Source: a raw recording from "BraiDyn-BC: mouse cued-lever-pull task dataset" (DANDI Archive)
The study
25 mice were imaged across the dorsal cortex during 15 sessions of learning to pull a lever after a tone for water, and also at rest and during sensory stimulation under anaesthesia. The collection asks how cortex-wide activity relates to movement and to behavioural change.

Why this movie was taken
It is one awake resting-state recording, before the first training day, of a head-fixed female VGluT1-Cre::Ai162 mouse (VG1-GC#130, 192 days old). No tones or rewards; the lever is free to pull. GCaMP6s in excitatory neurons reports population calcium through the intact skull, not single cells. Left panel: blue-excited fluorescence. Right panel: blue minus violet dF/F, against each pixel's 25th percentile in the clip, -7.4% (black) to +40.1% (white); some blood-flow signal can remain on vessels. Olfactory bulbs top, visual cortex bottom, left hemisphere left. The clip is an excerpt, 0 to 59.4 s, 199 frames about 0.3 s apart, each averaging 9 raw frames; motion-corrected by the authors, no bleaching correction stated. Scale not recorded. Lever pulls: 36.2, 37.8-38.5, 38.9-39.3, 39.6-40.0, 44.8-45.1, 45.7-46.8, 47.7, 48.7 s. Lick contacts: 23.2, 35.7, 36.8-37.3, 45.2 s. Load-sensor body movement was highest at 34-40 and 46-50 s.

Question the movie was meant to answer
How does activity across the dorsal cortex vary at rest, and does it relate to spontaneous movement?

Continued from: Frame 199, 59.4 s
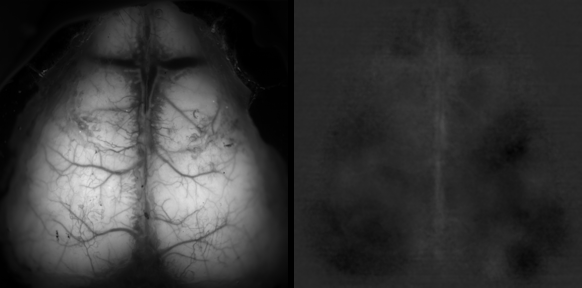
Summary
The mouse's dorsal cortex is a set of linked areas whose excitatory neurons raise GCaMP6s fluorescence when they fire and receive input. Callosal and thalamic connections probably explain why most patterns were nearly mirror-symmetric. At rest, the cortex cycled between quiet and brief regional states. Frontal cortex, with lateral somatosensory margins, ignited at 13.2, 17.4, 20.4, 26.1, 30.6-30.9 and 55.5 s, with weaker pulses at 9.9 and 50.7-54.0 s. Visual and retrosplenial cortex fired together at 8.1, 17.1 and 21.9 s. Almost the whole cortex fired together at 5.7-6.0 and 57.0 s. These events rose and collapsed within about a second, often below baseline, probably as drive was lost and inhibition took over. Around movement, activity became more sustained: paired somatosensory-parietal fields and visual cortex stayed raised from about 32.4 to 40.5 s, faded within 0.8 s of the last pull, and re-engaged from 44.4 to 48.9 s with renewed pulling. The olfactory bulbs followed the two movement bouts, peaking near 48.3 s, but fluctuated partly independently between them.

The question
The movie answers partly. It clearly shows that resting activity varies in strength, layout and duration: compare the near-quiet cortex at 0.0 s, visual firing at 8.1 s and frontal ignition at 13.2 s. Spontaneous movement accompanies a different regime. Averaged over 2 s, somatosensory and visual activity and the bulbs track body movement (correlations about 0.8-0.9), mostly because of the two bouts, and fall soon after the last pull of each. Anterolateral frontal activity hardly does (about 0.3), and its 26.1 s event came when body movement was less than half its average. Another resting mouse of the same line in this dataset showed the same split, with somatosensory and visual cortex rising during movement. One minute, two bouts, no face video, 2 s movement averages and residual blood signal cannot establish cause or separate preparation from feedback.

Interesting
1. Anterolateral frontal cortex repeatedly ignites and collapses on both sides, without logged pulls or licks at its onset. Aberrant events in some GCaMP6 lines are brief, above 10% dF/F, bilateral, largest in anterolateral cortex and recur at about 0.1-0.5 Hz (PMC5604087), which fits well; this line was not among those tested. The other resting mouse of this line never exceeded about 13% there. Unlogged orofacial movement or a spontaneous network state remains possible. Recurrence is certain; cause is not. Face video, jaw electromyography and local field recordings in this line and another indicator line would separate these.

2. The largest events lose half their signal in about 0.3 s, then dip below baseline, with much of the cortex near the display floor at 58.2 s. That is at or beyond the fast end of GCaMP6s decay in other transgenic mice (PMC4177405), so firing probably stops abruptly. Blue-excited fluorescence falls equally, so violet subtraction is not the cause; blood seems a smaller contributor, and a 25th-percentile baseline makes some dips inevitable. Silicon-probe recording with separate violet and reflectance traces would test this.

3. The olfactory bulbs often rise as cortex collapses (6.9, 14.1, 18.9, 21.0, 31.5 s), but not after 26.1 or 55.5 s and barely after 57.0 s. Sniffing or arousal changes could link them, or shared blood signal. Confidence is low; nasal airflow and pupil recordings, with lagged correlations across many sessions, would help.

